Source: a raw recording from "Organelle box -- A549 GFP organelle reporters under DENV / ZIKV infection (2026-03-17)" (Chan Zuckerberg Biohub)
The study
Live A549 human lung adenocarcinoma cells, each well carrying one GFP-tagged organelle marker (NPM1, H2BC21, ACTB, SLC3A2 or G3BP1), were imaged in 3D every 6 hours on a spinning-disk confocal under four conditions: two uninfected replicate wells, Dengue virus and Zika virus. Filming began a few hours after virus was added to the infected wells; the dose is not given.

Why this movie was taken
It is one uninfected control field (well B3), for comparison with infected fields carrying the same marker. Left panel: GFP-tagged ACTB, a marker for the actin cytoskeleton, as a maximum projection that may not span the cells' whole depth, with gamma 0.7 and fixed contrast; the brightest parts can saturate. Right panel: label-free phase of the same field, one plane, reconstructed from brightfield. Scale 0.353 µm per pixel. Only 5 frames, at 0, 6, 12, 18 and 24 h after the first, so cells can move, divide or detach unseen between them. Bleaching, drift and focus are uncorrected. Fields of one well may overlap and are not independent replicates. The field was not chosen for what it shows.

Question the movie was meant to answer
Without virus, do GFP-actin signal, cell shape and cell coverage change over 24 h, and if so how?

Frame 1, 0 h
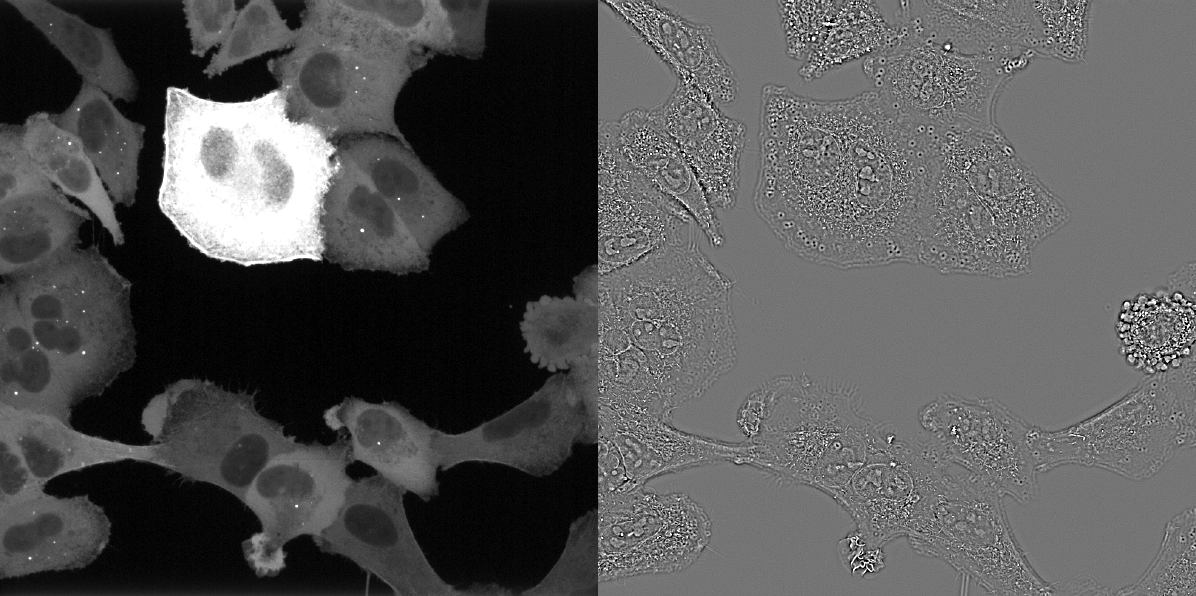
A549 cells are adherent lung epithelial cells whose shape depends on actin cycling between soluble monomers and filaments. Filaments polymerising at the edge push out lamellipodia and filopodia, while myosin-bound bundles and the cortex pull against adhesions. GFP-ACTB reports both pools, so brightness reflects tagged-protein level and cell thickness as well as filament assembly. This uninfected well tests how far signal, shape and coverage drift over 24 h without virus.

The cells start subconfluent, covering about 54% of the field, in loose clusters around a large bare area that leaves room to spread, migrate or divide. Most show diffuse cytoplasmic actin and darker nuclei, as expected if soluble actin is abundant and exported from nuclei. Fine spikes fringe some free edges, and slender processes bridge neighbours. Small bright puncta in many cells could be actin-rich vesicles or aggregates of the tagged protein.

One broad cell with two nuclei far outshines the rest, probably through higher expression. Bright bundles line its free edges. Only the upper edge is clearly concave, which suggests contractile tension between anchored corners; the lower edge bows outward. In other epithelia, actin cables assemble at concave fronts while convex fronts crawl on adhesions (PMC10482382). Beside it, two dimmer cells of slightly different brightness meet along a straight border, one nucleus each. A cell on the left holds several nuclear profiles, perhaps from failed division or fusion, or from closely packed neighbours. At the opposite side, a rounded cell is covered in blebs. Its nuclear shadow makes mid-mitosis less likely, but it may be dying, poorly attached or just leaving division, and one frame cannot decide.

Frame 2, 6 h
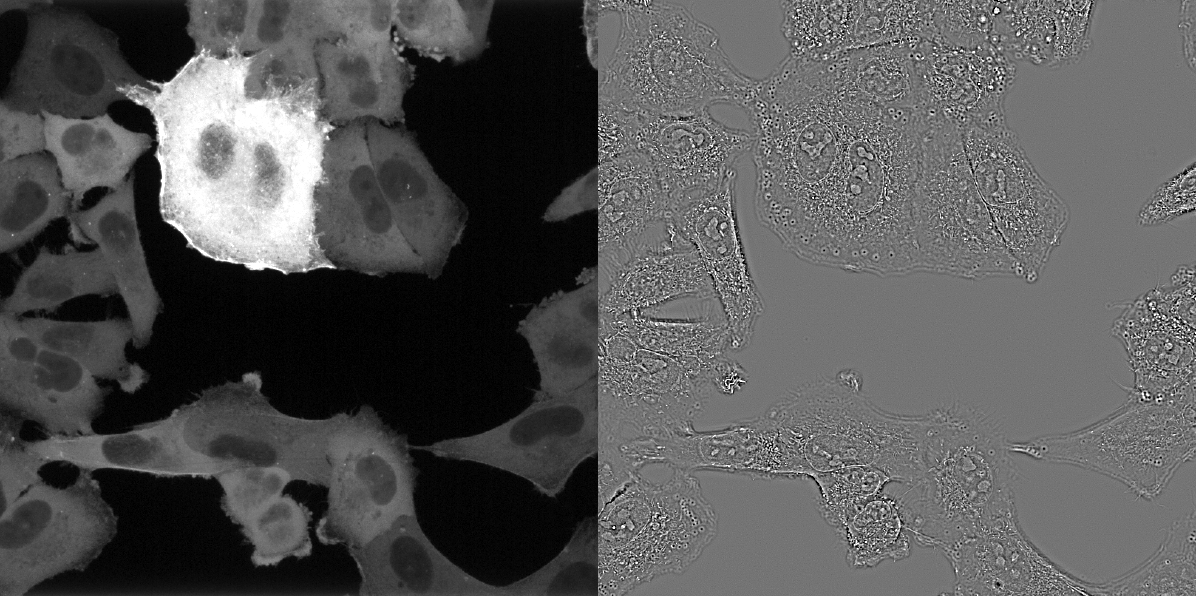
The uninfected cells are remodelling their edges and changing partners, with a modest gain in coverage, from about 54% to 59% of the field; the large bare area shrinks a little but stays open. The brightest cell has pushed its formerly concave upper margin outward to meet its neighbours, and now extends a ragged process toward a dimmer cell. A fibrous actin mesh lies across its border with one neighbour, probably ruffles or an overlapping lamella, so protrusion has outweighed edge tension there. Its lower edge keeps the bright cortical bundle and its outward bow.

Beneath the elongated lower group, two small, rounded cells of matching brightness now sit side by side where one larger nucleated cell stood, probably daughters that have not yet respread.

The blebbed cell's position now holds a flatter cell with fine edge spikes and a few remaining blebs. If it is the same cell, it respread, which argues against death. On the opposite side, gaps open between cells, consistent with retraction and migration, though identities are uncertain after 6 h. In the group with several nuclear profiles, a border now sets the upper nucleus apart from the others, so at least part of that group is separate cells.

Bright actin puncta have fallen by roughly two thirds per cell area. The diffuse signal in the same cells is unchanged, so turnover or focus explains this better than bleaching.

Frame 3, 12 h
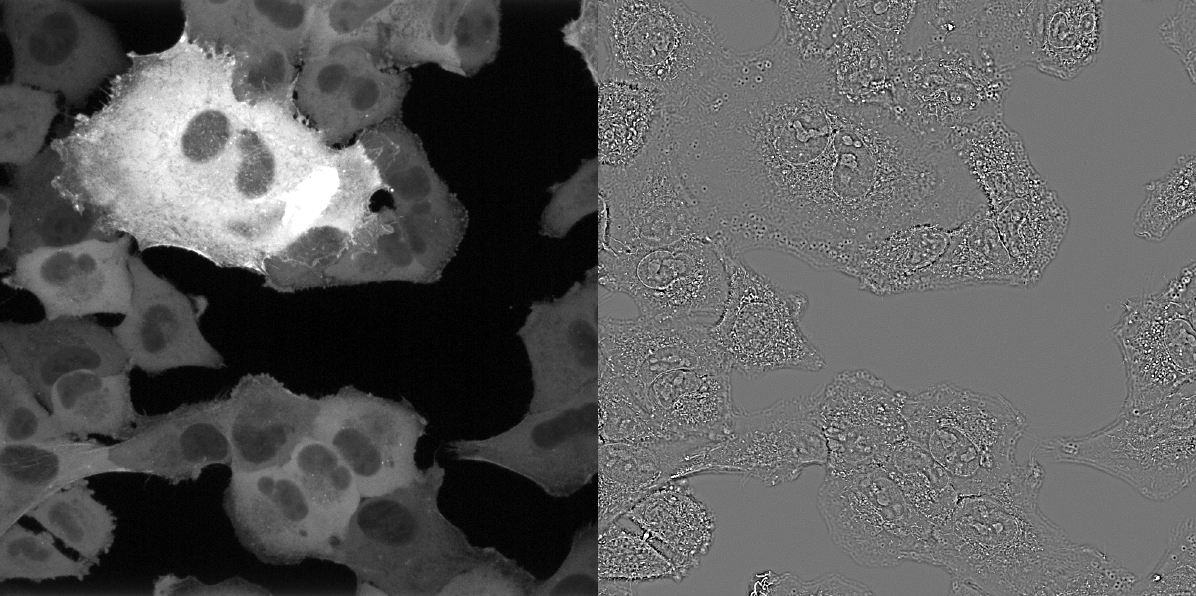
The brightest cell has flattened and crept over or under its neighbours: its area has grown by about a third, and it now reaches far to both sides, with fine spikes and ruffles along the margins overlapping dimmer cells. Its cytoplasm is mostly less saturated, a fibrous mesh shows through, and its nuclei stand out darker. Thinning explains this more simply than loss of actin, since the dimmer cells have not faded. One side holds a sharply bounded, intensely bright slab, perhaps a fold or dense actin accumulation; phase shows no matching structure. A stretch of its lower free edge has become concave but keeps its bundle, so tension and protrusion coexist. Both nuclei persist, supporting stable binucleation.

As this cell advances, the two neighbours beside it give way to a narrow, granular crescent around its margin. The crescent appears to hold about four nuclei, so both neighbours may have divided unseen, though another cell could have joined them.

Elsewhere, the small cells below the elongated group have apparently spread and joined it as a compact cluster. At the lower left, a straight cleft separates two nucleated halves where one nucleus was clear at 6 h, and a small refractile body bridges the cleft like a midbody, so these are probably daughters finishing division. The spindle-shaped cell, if correctly matched, has broadened into a triangle. Coverage has reached about 68%, and some gaps on the left have narrowed, but the central bare area remains.

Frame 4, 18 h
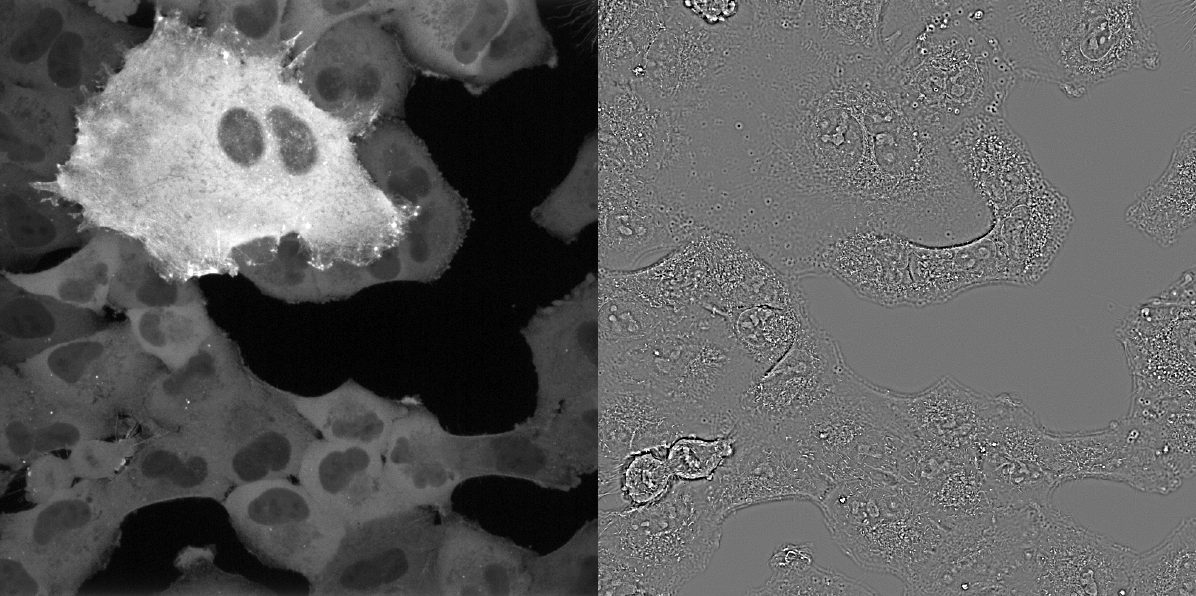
The uninfected cells are now closing ground, covering about 76% of the field: the left-hand group and the compact cluster have merged into a nearly continuous sheet, and an extended cell links it to cells on the right. The central bare area has shrunk by more than a quarter and is almost enclosed. Smooth concave margins suggest tension across the joined cells. Spreading and migration probably contribute most, with a further share from division.

Division is now visible at the lower left, where two rounded, refractile cells are joined at a waist. Each lacks a normal nuclear shadow and instead holds a narrow bar that excludes GFP-ACTB. The bars face each other about 16 µm apart, as separated chromosome plates would in late anaphase or telophase, though there is no DNA marker. Actin-rich retraction fibres still tie the pair to the surroundings.

The brightest cell has spread further, to about twice its starting area, and has lost the intense slab, so that was a transient fold or accumulation. Its lower edge has also exchanged the continuous concave bundle for a ragged, spiky rim, partly overlapping neighbours, consistent with protrusion and new contacts relaxing edge tension. Both nuclei persist, now side by side. Its GFP-ACTB remains high and dimmer cells show no obvious loss, giving little sign of general decline or strong bleaching.

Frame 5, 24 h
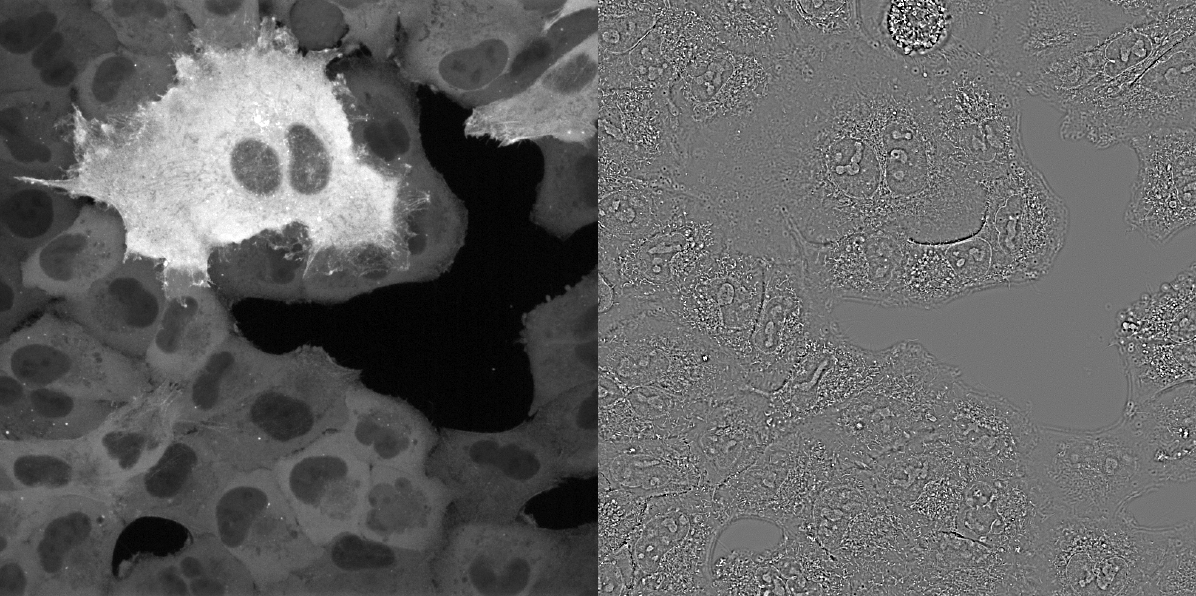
Uninfected cells keep filling open ground, now covering about 86% of the field: the lower gaps have shrunk, and the sheet below the main bare area is more continuous, though that area remains open. On the far side of it, a moderately bright cell has entered with a broad, spiky actin-rich front, suggesting active migration. The dividing pair at lower left is gone, and flat nucleated cells occupy the spot, consistent with respreading daughters. A rounded cell at the top has diffuse GFP-ACTB and no clear nuclear shadow, which would fit mitosis, though detachment or death remains possible.

The brightest cell has drawn in its left and upper-left margins while edging forward on the opposite side, leaving a long tapered process behind and a deeper notch below. Its area has fallen by about a tenth and it has brightened slightly. Bleaching cannot reverse, so this fits cell thickness setting much of its brightness. Fine filaments fringe its overlap with neighbours, either retraction fibres or thin protrusions. Both nuclei persist.

Over 24 h without virus, coverage rose in every interval and shapes changed repeatedly, while GFP-ACTB showed no obvious general loss. Infected fields must be judged against this turnover.

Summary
These uninfected A549 cells spread, migrate, divide and pull on one another by cycling actin between a soluble pool and filaments, and GFP-ACTB reports both. At 0 h, loose clusters surrounded a large bare area, and spiky protrusive margins coexisted with smooth, bundle-lined edges that suggest tension. By 6 h the cells had changed shape and neighbours with a modest gain in coverage. By 12 h the brightest binucleate cell had flattened across dimmer neighbours, which were reduced to a crescent around it, and the lower cells had compacted into a cluster. By 18 h the left and lower groups had joined into a nearly continuous sheet, whose smooth concave margins suggest shared tension. At 24 h the lower gaps were smaller, though the main bare area remained open. Spreading and migration probably drove most of this filling. Division helped: nuclear profiles rose from just under 30 to just over 40 by eye, probable daughter pairs appeared at 6 and 12 h, and a cell at 18 h looked caught in late anaphase or telophase and was replaced by flat cells.

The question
Largely answered for this field. Coverage rose in every interval, from about 54% to 59, 68, 76 and 86% of the field, so bare substrate fell from nearly half to about a seventh. Three other uninfected fields filled in the same way. Cell shape changed in every interval, from loose and elongated groups toward a more continuous sheet, while individual cells kept protruding and retracting. GFP-ACTB in the dimmer cells stayed level, its median within a few per cent throughout. The brightest cell looked less saturated as it spread to about twice its starting area by 18 h, then brightened slightly when it shrank by a tenth at 24 h; that reversal favours flattening over bleaching or lower expression. Saturation, gamma, projection and cell turnover still prevent a firm verdict on actin amount, and fields of one well are not independent replicates.

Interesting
First, the brightest cell kept two nuclei throughout and stayed unusually broad, probably as a stable product of failed division or fusion. I am confident of the binucleation, but not of its origin or any link to high GFP-ACTB. DNA-content measurements and lineage imaging every few minutes could test these.

Second, its margin overlaps the neighbours from 12 h, with their nuclei visible through or beside it, while phase shows those neighbours as a granular crescent. Overlap is likely, but which cell lies on top is unknown. The unprojected z-stack with a membrane marker would show this. The crescent appears to hold about four nuclei where two cells stood at 6 h, so both may have divided; identities are moderately certain.

Third, bright actin puncta in the dimmer cells fell by roughly two thirds per cell area between 0 and 6 h, then stayed low without vanishing. Two of the three other uninfected fields showed a smaller fall over the same interval. Steady diffuse signal makes bleaching an unlikely cause. They could be endocytic structures or tag aggregates cleared after handling, or lost to focus; confidence is low. Endosome markers, phalloidin and undisturbed control wells could separate these.

